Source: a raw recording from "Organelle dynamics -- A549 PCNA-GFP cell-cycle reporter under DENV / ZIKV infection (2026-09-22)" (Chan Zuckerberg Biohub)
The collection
Live human lung adenocarcinoma A549 cells, endogenously tagged with PCNA-GFP and seeded at 70,000 per well, were left uninfected (C2) or infected at MOI 5 with Dengue (C3) or Zika virus (C4), 28 fields per condition. They were imaged in 3D on the mantis correlative label-free and light-sheet microscope, to follow the cell-cycle reporter with and without infection.

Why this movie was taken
It is one of the uninfected comparison fields; nobody chose it for what it shows. Left: PCNA-GFP fluorescence (white), a reporter of DNA replication foci in S phase. Right: label-free phase of the same field, one plane. 91 frames, 30 min apart, from 3 h to 48 h after the other wells were infected; 0.227 µm per pixel. The fluorescence is a projection that may not span the cells' whole depth, reduced in size, shown at gamma 0.55 with fixed contrast; the brightest parts can saturate. Bleaching, drift and focus are uncorrected. No channel reports infection, and the machine-predicted nucleus and membrane channels are not shown. Fields of one well can overlap, so they are not independent replicates.

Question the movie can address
How do PCNA signal, cell cycle and cell appearance behave over about two days without virus?

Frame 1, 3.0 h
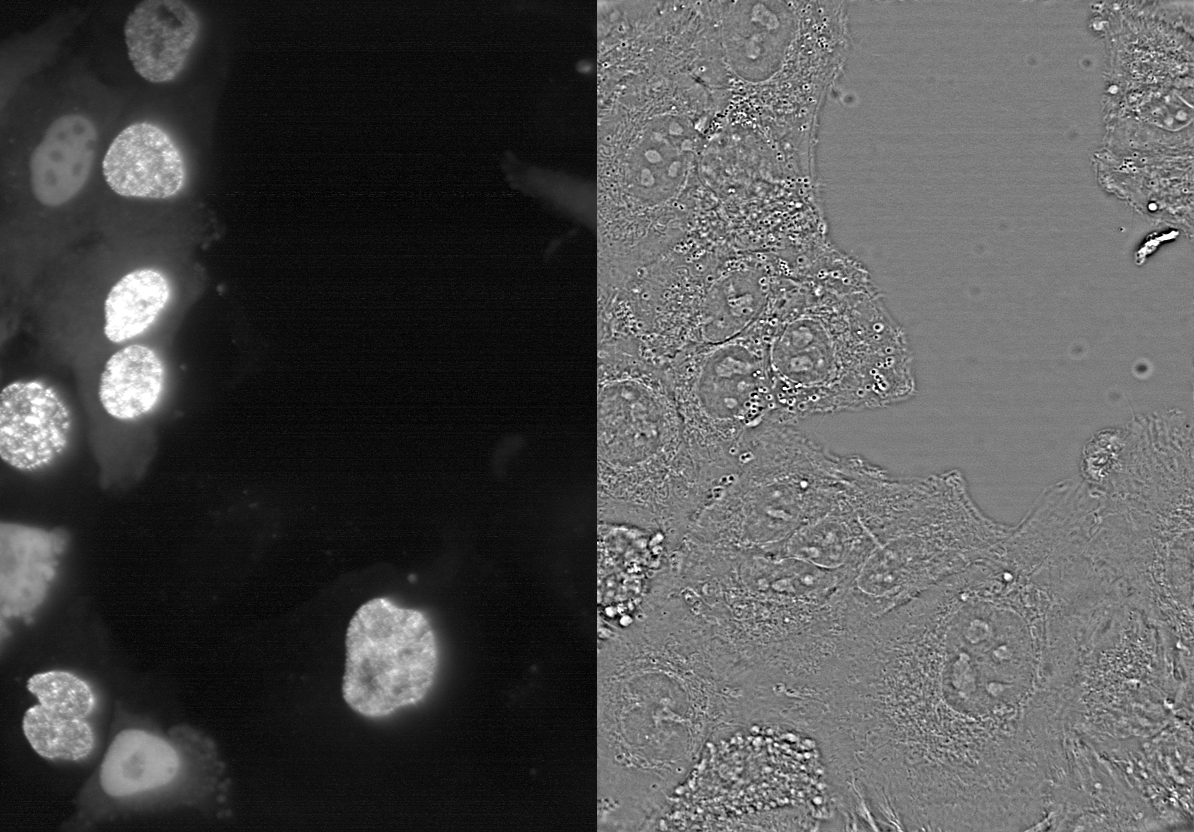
These A549 lung carcinoma cells carry GFP on their own PCNA, the ring-shaped clamp that tethers DNA polymerase to its template. Clamps gather at replication sites during S phase, giving a punctate nucleus. In G1 and G2, PCNA is mostly diffuse and left out of nucleoli, and at mitosis it spreads through the cell once the nuclear envelope breaks down. This uninfected well shows how that cycle runs over two days without virus.

The cells are cycling out of step, and many are replicating DNA. Several nuclei are densely speckled, including a close pair that could be sisters, while the nucleus at the left edge carries coarser, separate foci, suggesting a different, perhaps later, stage of S. A dim, smooth nucleus with dark nucleolar holes is in G1 or G2; one frame cannot say which. A bilobed nucleus and a very large one, both textured, fit the irregular ploidy of this line.

Two thick, granular cells have diffuse PCNA: one keeps a nuclear outline, while the other, ragged-edged, could be mitotic or dying. A central cluster has clear nuclei and nucleoli in phase but almost no GFP, so those cells probably express little tagged PCNA, and their cycle stage cannot be read. The spread cells border open substrate, leaving room to migrate and divide.

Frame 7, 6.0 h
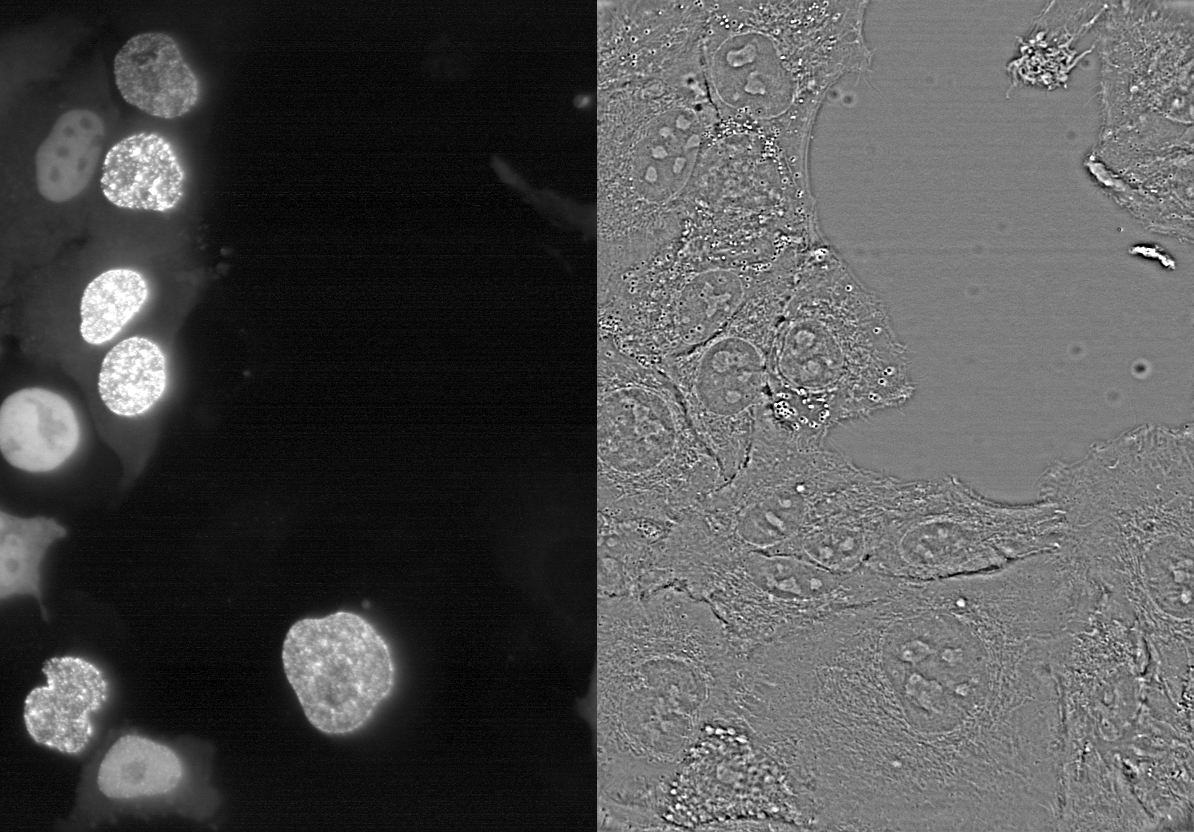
The left-edge cell has finished replicating its DNA and entered G2. Its coarse foci stood out sharply until 4.5 h, dwindled to a few large spots over a diffuse background by 5.0 h, and were gone by 5.5 h, leaving smooth PCNA around dark nucleoli. This supports the earlier suggestion of late S, when, in other cells, heterochromatin replicates in fewer, larger clusters. The clamps were probably unloaded as the last forks finished; the nucleus stays bright, so PCNA was released rather than lost.

The other replicating cells continue through S. The second nucleus from the top has gathered its fine speckle into coarser, brighter foci, probably moving toward mid or late S, while the close pair remains densely speckled. The smooth, dim nucleus has not changed.

The ragged cell is not clearly dying: it sent out blebs and protrusions, then flattened, and now shows a nucleus with nucleoli. It may have left mitosis before 3 h, or simply respread.

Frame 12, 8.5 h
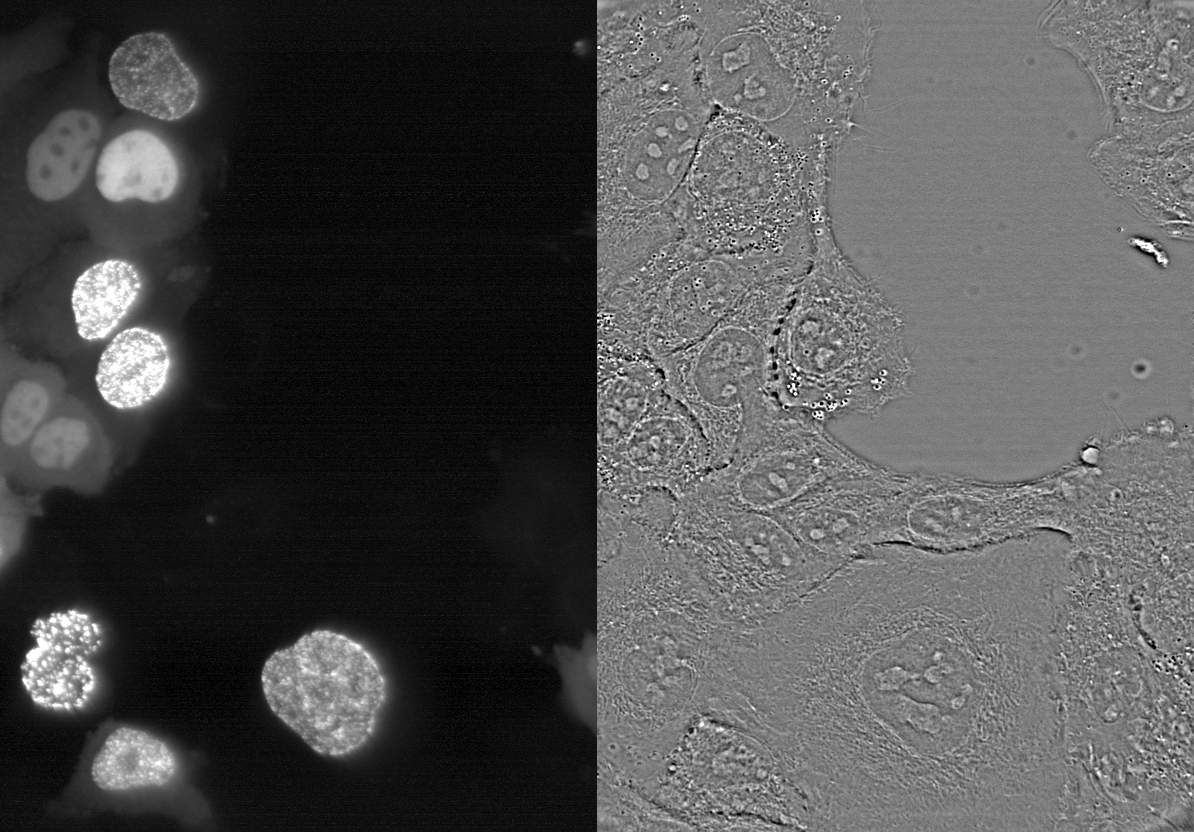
The left-edge cell has gone from G2 through mitosis to two daughters. Its PCNA was still confined to the nucleus at 6.5 h. By 7.0 h PCNA filled the cell around a faint darker band, probably the chromosomes, showing that the nuclear envelope had broken down. Two cell bodies were separate by 7.5 h, and by 8.0 h each had rebuilt a nucleus that was importing PCNA, although much remains in the cytoplasm. G2 therefore lasted only about 1 to 2 h here, and its order confirms the late-S reading.

The second nucleus from the top followed the same exit from S: coarse foci at 7.0 h, a few at 7.5 h, and smooth PCNA from 8.0 h. Meanwhile, the lowest cell starts S gradually. Its diffuse nucleus gained sparse, faint foci from about 6 h and was densely speckled by 8.0 to 8.5 h, so it was probably in G1 and has begun loading clamps at new forks. The bilobed nucleus has gathered brighter, coarser foci, suggesting progress toward mid or late S, while the close pair still replicates.

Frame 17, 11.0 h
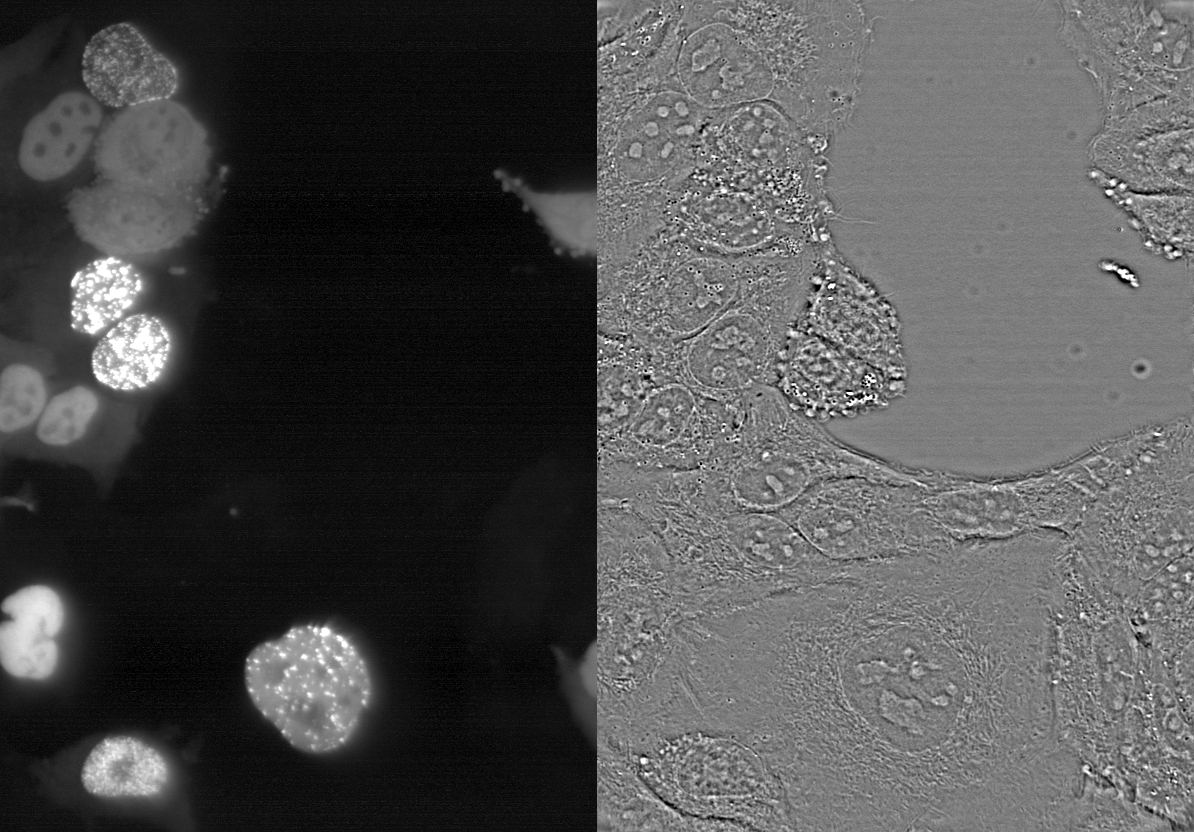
Two more cells divide, and the second nucleus from the top closes its cycle much as the left-edge cell did. By 9.0 h it has rounded up, with PCNA spread through the cell around a band that is probably the metaphase plate. Two daughters are present by 9.5 h and spreading by 10.0 h. Its G2 lasted about 0.5 to 1.5 h. At 11.0 h PCNA still fills both daughters, so nuclear import is incomplete, whereas the older left-edge daughters now hold more of theirs in the nucleus. The weakly tagged cell bordering the open substrate, flat at 9.5 h, is round at 10.0 h, split at 10.5 h and respreading at 11.0 h.

The bilobed nucleus finishes S: its foci thin out, mostly at the rim, at 9.5 h, and PCNA is nearly smooth from 10.0 h. The giant nucleus coarsens until 10.5 h, then suddenly shows sparse foci over released, diffuse PCNA, suggesting late S. The close pair coarsens in step, as sisters would.

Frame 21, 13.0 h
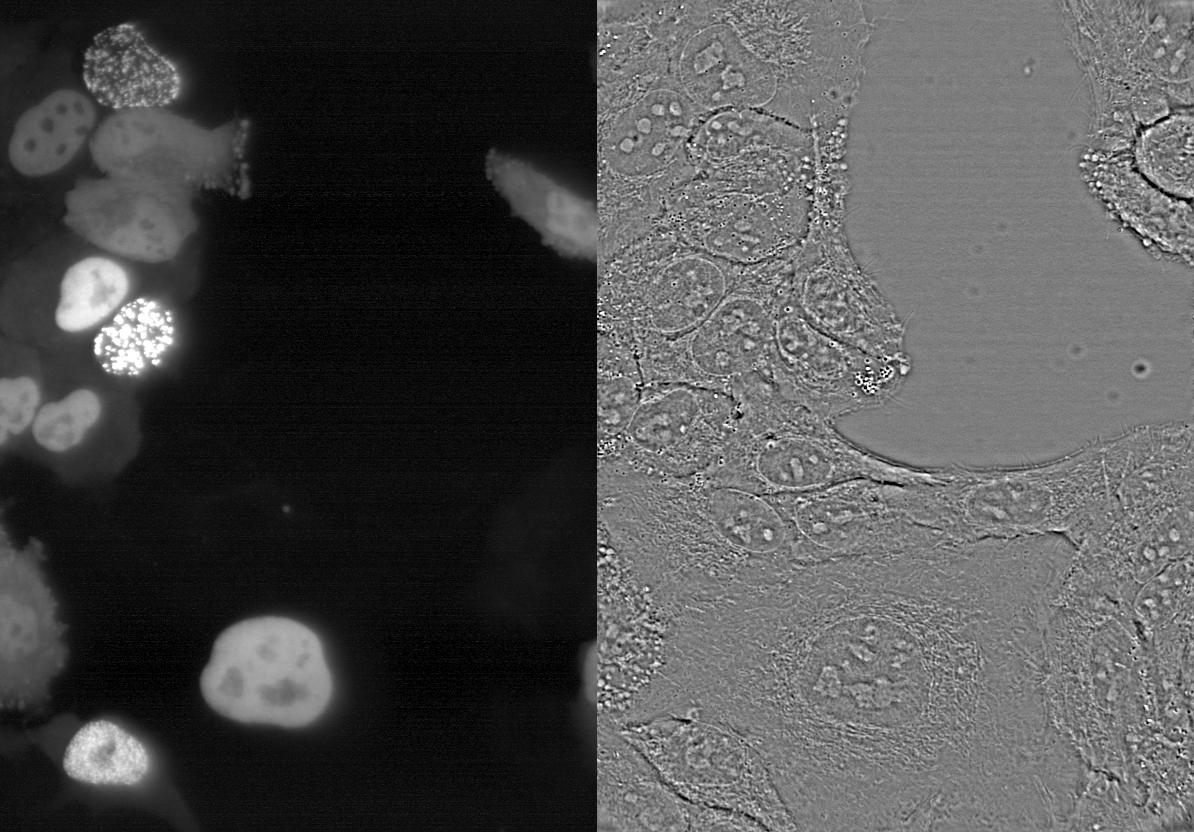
The giant nucleus and the upper nucleus of the close pair finish replication, while the bilobed cell enters mitosis. The giant nucleus loses nearly all its foci between 11.0 and 11.5 h, keeps a few small ones near the rim, and is smooth by 12.5 h. Its last forks probably finished almost together, releasing their clamps into the nucleoplasm, so its size did not prevent completion of S. The upper pair member changes as abruptly, from foci at 11.5 h to smooth PCNA at 12.0 h, whereas its neighbour still carries coarse clusters at 13.0 h. If they are sisters, they now differ by at least an hour.

The bilobed cell is round with PCNA throughout by 11.5 h, implying envelope breakdown after a G2 of about 1 to 2 h. A smaller body respreads from 12.5 h, probably one daughter, the other lying outside the field.

The recent daughters flatten, and their nuclei reappear as PCNA import proceeds. The lowest nucleus still replicates.

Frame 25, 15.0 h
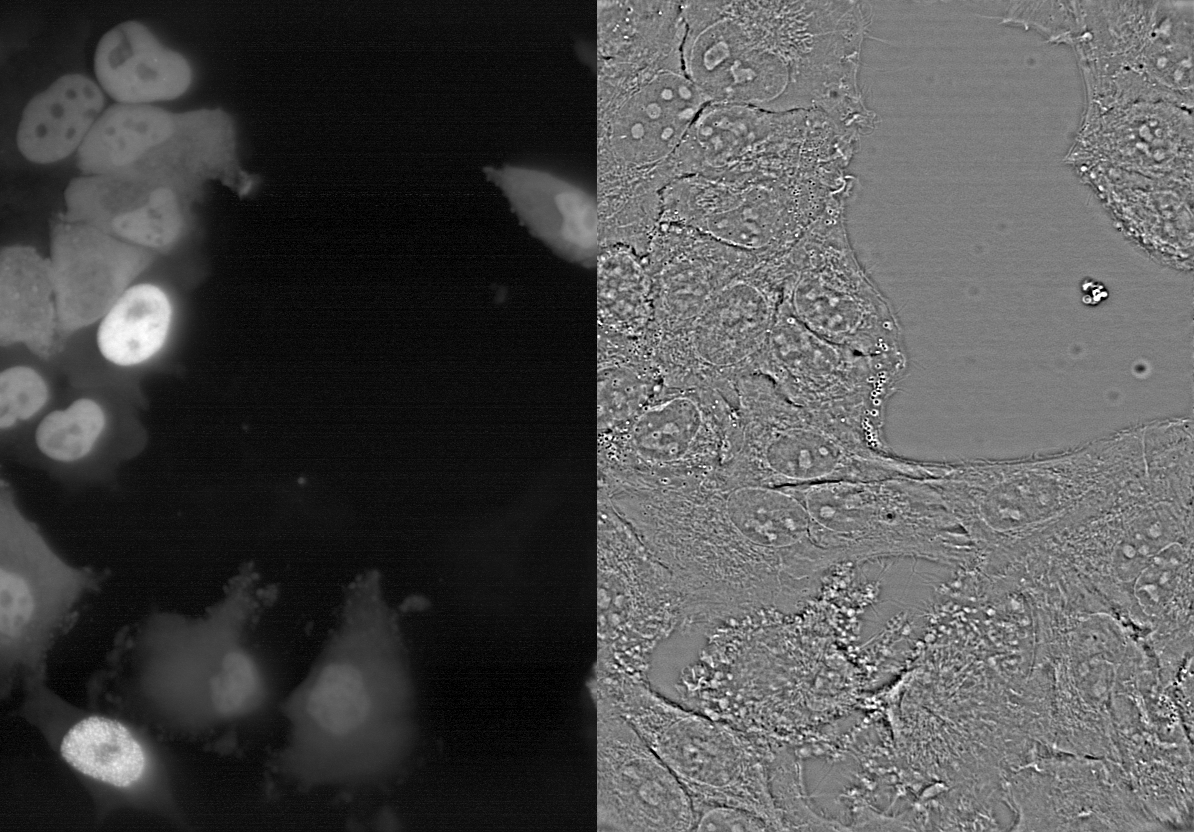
The giant cell has divided in two, so its unusual size blocked neither S phase nor mitosis. PCNA was confined to its smooth nucleus at 13.5 h but filled the cell by 14.0 h, after envelope breakdown and a G2 of about 1 to 2 h. The cell was then retracting from the substrate, leaving radiating retraction fibres, and was round by 14.5 h, with faint dark bands that may be separating chromosomes. By 15.0 h two daughters are respreading, each with a visible nucleus importing PCNA; equal DNA segregation cannot be judged.

The upper member of the close pair rounds at 13.5 h and is two bodies by 14.0 h. Its neighbour passes from large clusters at 13.5 h to a few spots at 14.0 h and smooth PCNA at 14.5 h, leaving S about 2 h or more behind. The topmost nucleus also finishes: its foci collapse between 14.0 and 14.5 h and are gone by 15.0 h. The lowest nucleus is still speckled, more than 6 h after its foci appeared.

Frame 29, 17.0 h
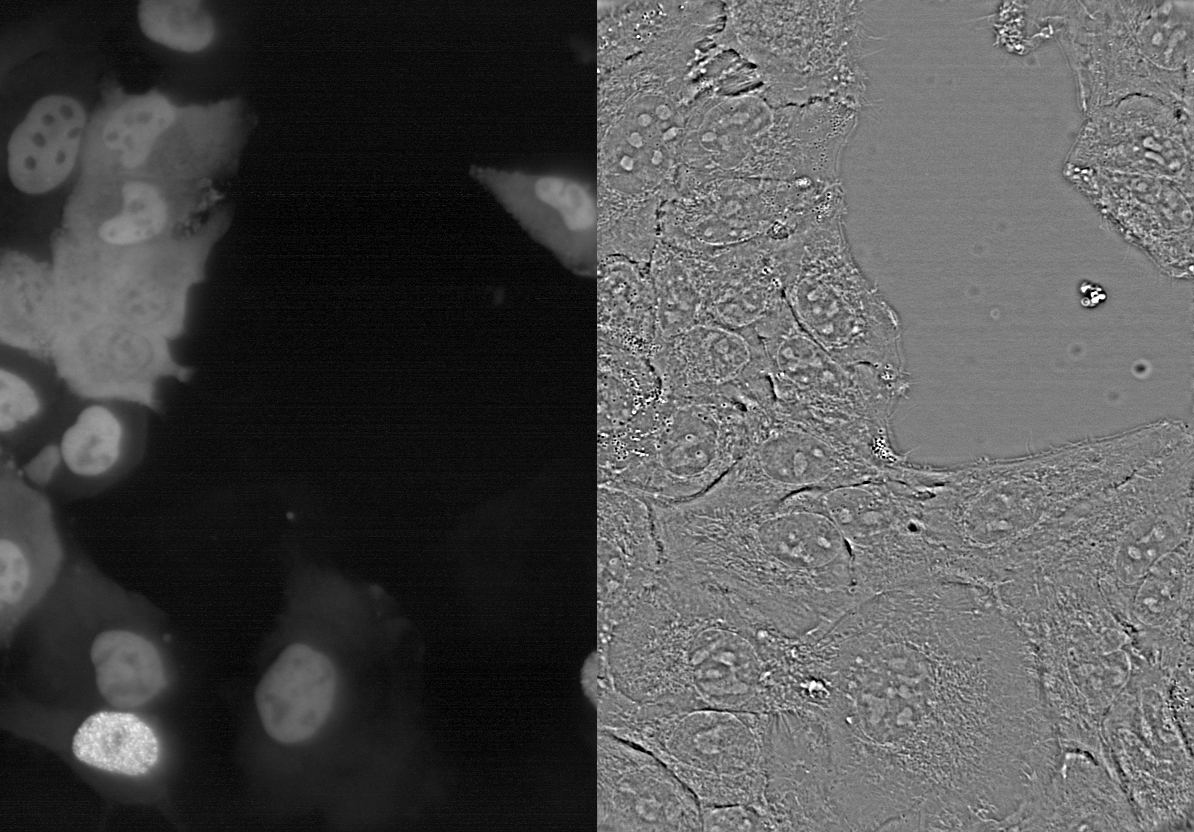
The lower member of the close pair now divides, keeping the roughly 2 h lag behind its neighbour that opened at the end of S. Its PCNA is still nuclear at 15.0 h but fills a rounded cell by 15.5 h, anchored by retraction fibres, so G2 lasted about 0.5 to 1.5 h. Two daughters are present by 16.0 h and flatten by 17.0 h, with PCNA still mostly spread through their cytoplasm and only faint nuclear outlines.

The giant cell's daughters are further along. Their blebbing edges smooth as they respread, and PCNA now sits mainly in well-defined nuclei over a fainter cytoplasm, probably from continued import plus thinning of the cell. Neither nucleus shows foci, consistent with G1; one is indented.

The topmost nucleus, moving out of the field, stays smooth and intact, so its G2 has lasted at least 2 h, longer than most seen here. The lowest nucleus is still replicating after at least 8.5 h, its speckle now somewhat coarser.

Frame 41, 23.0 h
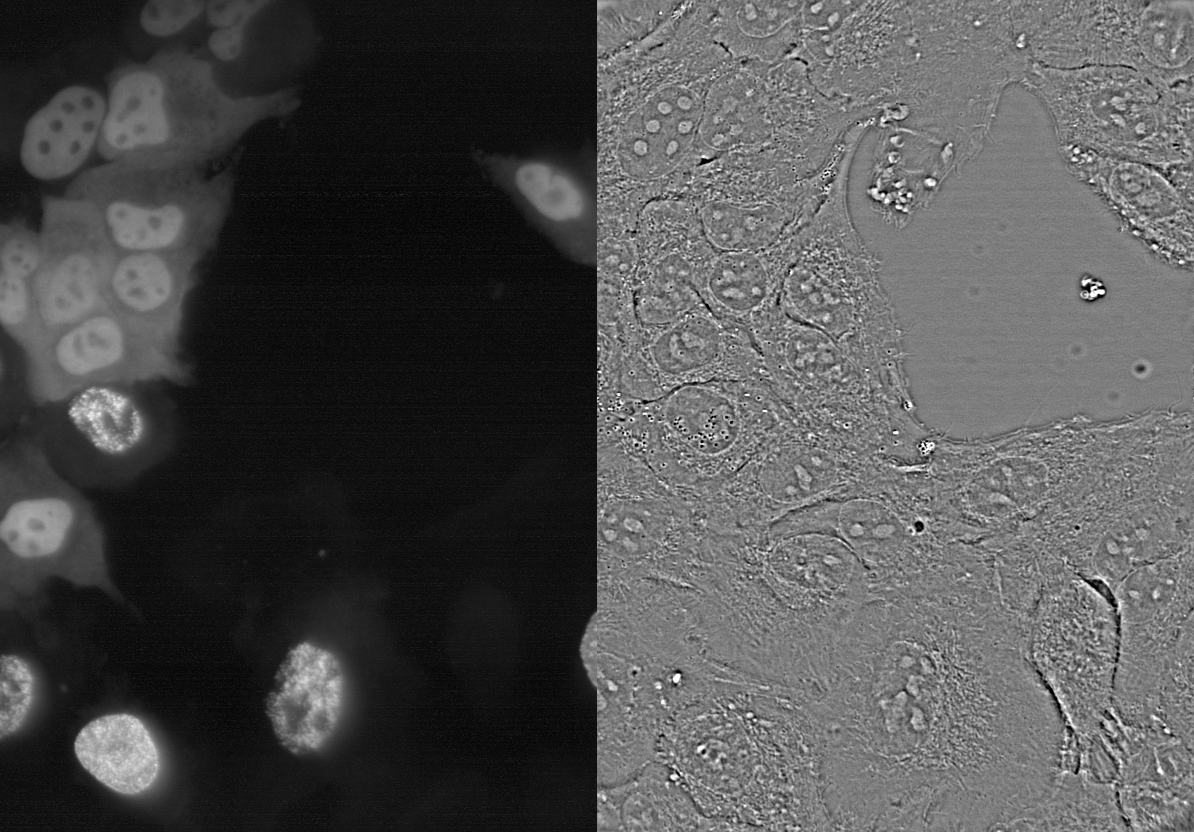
Daughters from the first divisions begin DNA replication, so the population is feeding a second wave into S phase. The nucleus just below the bright cluster belongs to a daughter of the left-edge cell. It is smooth until about 20 h and speckled by 21.0 h, after a G1 of about 13 h, and by 23.0 h its clamps form coarser clusters. The broad, flat cell near the bottom and the large nucleus moving out at the left edge are the giant cell's two daughters. Both are smooth at 21.5 h and speckled at 22.0 h, so their G1 lasted only about 7 h and ended within the same half hour.

The lowest nucleus has been replicating for at least 14.5 h and is finely speckled again, so the earlier hint of coarsening was not steady progress. Its forks may be slow or its genome large.

The topmost cell divides: PCNA fills a round cell around a faint plate at 17.5 h, two blebbing bodies lie there at 18.0 h, and two nuclei are visible by 18.5 h. One is irregular, with a smaller lobe, perhaps from uneven chromosome segregation. The younger daughters lower in the cluster now hold smooth PCNA in clear nuclei, consistent with G1. Spreading cells narrow the open substrate, while a weakly tagged cell at lower right retracts, perhaps entering mitosis.

